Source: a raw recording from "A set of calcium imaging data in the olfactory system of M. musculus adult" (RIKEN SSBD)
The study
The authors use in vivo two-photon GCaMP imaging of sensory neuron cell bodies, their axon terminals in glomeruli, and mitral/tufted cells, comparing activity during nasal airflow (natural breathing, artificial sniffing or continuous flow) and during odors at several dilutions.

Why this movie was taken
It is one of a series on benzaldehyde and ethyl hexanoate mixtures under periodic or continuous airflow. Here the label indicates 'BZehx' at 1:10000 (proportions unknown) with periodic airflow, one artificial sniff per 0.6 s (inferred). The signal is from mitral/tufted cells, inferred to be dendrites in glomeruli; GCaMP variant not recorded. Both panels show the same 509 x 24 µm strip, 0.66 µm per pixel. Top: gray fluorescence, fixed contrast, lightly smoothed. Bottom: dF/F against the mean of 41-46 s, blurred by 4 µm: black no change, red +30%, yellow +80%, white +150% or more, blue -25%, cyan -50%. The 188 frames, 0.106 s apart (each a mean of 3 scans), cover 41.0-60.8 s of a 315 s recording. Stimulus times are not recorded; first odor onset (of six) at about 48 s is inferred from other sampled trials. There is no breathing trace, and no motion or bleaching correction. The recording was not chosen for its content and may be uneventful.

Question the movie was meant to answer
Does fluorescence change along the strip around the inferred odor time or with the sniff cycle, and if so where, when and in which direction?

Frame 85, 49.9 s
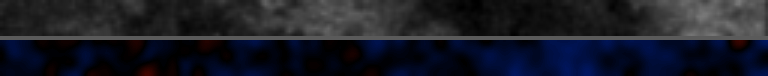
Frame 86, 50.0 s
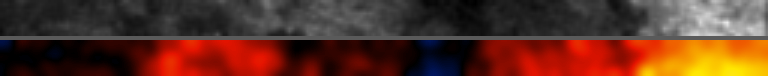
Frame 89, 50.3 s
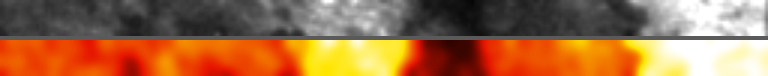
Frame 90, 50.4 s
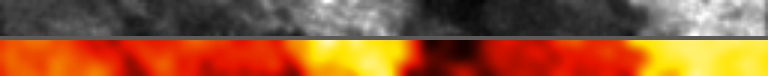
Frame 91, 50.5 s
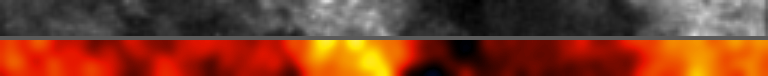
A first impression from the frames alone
The odor burst starts at the phase where the airflow rhythm should be at its trough. Seen: pre-odor troughs fall near 41.0, 44.6, 48.2 and about 49.4-49.5 s, so the next 0.6 s trough is due near 50.0-50.1 s and the next airflow peak near 50.3-50.4 s. Instead calcium jumps to about 60% at 50.0 s and peaks at 50.1-50.2 s, with a second peak at 50.7-50.85 s. Both peaks come roughly 0.1-0.2 s earlier in the cycle than the airflow peaks. Later troughs (about 54.9, 58.4-58.5 and 60.8 s) remain close to the old phase, so the rhythm was not clearly reset. Inference: odor drive may lag its sniff by a large part of a cycle, may not be gated by the sniff, or the pre-odor rhythm may be delayed by another process (circuit filtering or depth movement). This bears on whether the two bursts are two sniffs.

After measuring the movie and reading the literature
Odor bursts precede the airflow rhythm's usual peak
In one glomerulus of a mouse's smell centre, which pulses gently with each puff of air, all four odor bursts seen in two recordings came about a quarter of a cycle before its usual peak without resetting the rhythm, which resembles published odor-evoked phase shifts, although odor arrival times were not recorded.

The deciding test cannot be run: there is no valve or nasal-pressure trace, and only the first of six odor presentations is shown. The timing below is therefore seen, but its cause is not.

Before odor, the mitral/tufted signal rises and falls every 0.6 s. In the end glomerulus this rhythm is steady enough to extrapolate. A trough was due at 50.04 s and peaks at 50.34 and 50.94 s. Instead fluorescence rose most steeply at 50.02 s and peaked at 50.19 and 50.80 s. Across both periodic-airflow movies, 4 of 4 odor bursts there peak 0.13-0.15 s early, against 0 of 22 resting cycles, the earliest of which is 0.031 s early. The first reader's observation is correct.

Display and averaging do not produce it. Each frame is a mean of three scans, about 0.1 s, which blurs burst and rest alike; the advance is about 1.4 frames, so its size is good to a few hundredths of a second. Changing gamma or frame interval leaves it at 0.13-0.16 s. Unclipped pixels agree, lateral movement is negligible and simulated indicator kinetics do not advance the burst. Excerpting limits the sample, not the timing. Depth movement was not measured.

The advance is uneven: 27 and 28 of 46 column bins peak early in the two movies. The mid and left glomeruli do not peak early, though they start rising 0.05-0.1 s early. Against a simple shift, the second burst's steepest rise is hardly early in two other regions, and the end rhythm in main is 0.036 s later after odor. It was not reset, but not perfectly unchanged.

Both movies probably show one field in one animal, so the claim covers that strip only. Matching phases at odor onsets 1.3 s apart suggest that odor is timed to the airflow cycle, weakening the reader's ungated alternative. Under continuous airflow the resting rhythm almost disappears, yet odor still gives two bursts 0.61 s apart. The bursts need not be two sniffs; pulsed odor delivery is simplest, and odor arrival time may explain part or all of the advance.

The result fits known work. The nearest paper opened, PMC12506969, relays the probable source study (Iwata et al. 2017, not openly available) as showing glomerulus-specific airflow oscillations shifted in phase by odor. PMC7378796 describes odor-evoked phase advance in mitral cells. What remains is a measured value for one mixture in one strip: real and repeated, but not a new finding.

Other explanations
1. Odor-pulse arrival at the nose sets the early phase, without neural phase coding (about 0.3). For: two bursts about 0.6 s apart under continuous airflow. The mid and left glomeruli rising later could reflect later arrival or slower responses. Not separable without valve and pressure traces.
2. Odor not gated by the cycle, chance phase (about 0.05). Against: matching phase in 2 of 2 movies.
3. Resting rhythm produced or delayed by depth movement (about 0.05). For: nearly all columns oscillate almost in phase. Against: lateral shift negligible, amplitude 5-34% by column, regional phases differ by about 0.06 s; rhythm almost absent under continuous airflow. Depth movement not measured.
4. Indicator kinetics or clipping (about 0.02). Nine simulated settings gave no first-burst advance and at most 0.014 s for the second; unclipped pixels agree.
5. Lasting rhythm reset: against, later phase within 0.04 s. A single extra air pulse at 50.0 s cannot be excluded without a pressure trace, but would have to recur at the same phase in _12.

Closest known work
PMC12506969 (passages read): nearest; relays Iwata 2017's airflow oscillations and odor-evoked phase shifts. Same phenomenon; the passages give no direction or size of shift, so what is left here is a number (0.13-0.15 s early, 4 of 4 bursts in one region) for one mixture.
PMC7378796 (passages read): says mitral cells use phase advance in odor responses (citing Fukunaga 2012 and Igarashi 2012), thought to reflect greater resting inhibition; GCaMP6f sniff-locking lags spikes by 75-100 ms. Same direction; single cells rather than glomerular strips.
PMC6597857 (passages read): inhalation-linked calcium timing by cell type under artificial inhalation; clean-air responses were rare there.
PMC3027679 (passages read): imposed nasal flow reshapes rat bulb odor responses; no comparison of odor phase with resting phase in the passages read.

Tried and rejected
A first fit that let the odor burst fall inside the pre-odor window for _12 and _11 gave poor phases; redone with movie-specific windows. In a check the second-burst values for mid and left are the search-window edge, because those bursts have no clear separate peak there, and are not used. My earlier statement that mid and left show no advance was too strong: their peaks are not early but their half-rise is. Lateral motion, repeated frames, clipping, indicator kinetics, gamma and frame interval were tested and do not explain the end-region advance. The dim inter-glomerular region was too irregular in _12 to serve as a clock. Searches by title, authors and topic did not find the source paper.

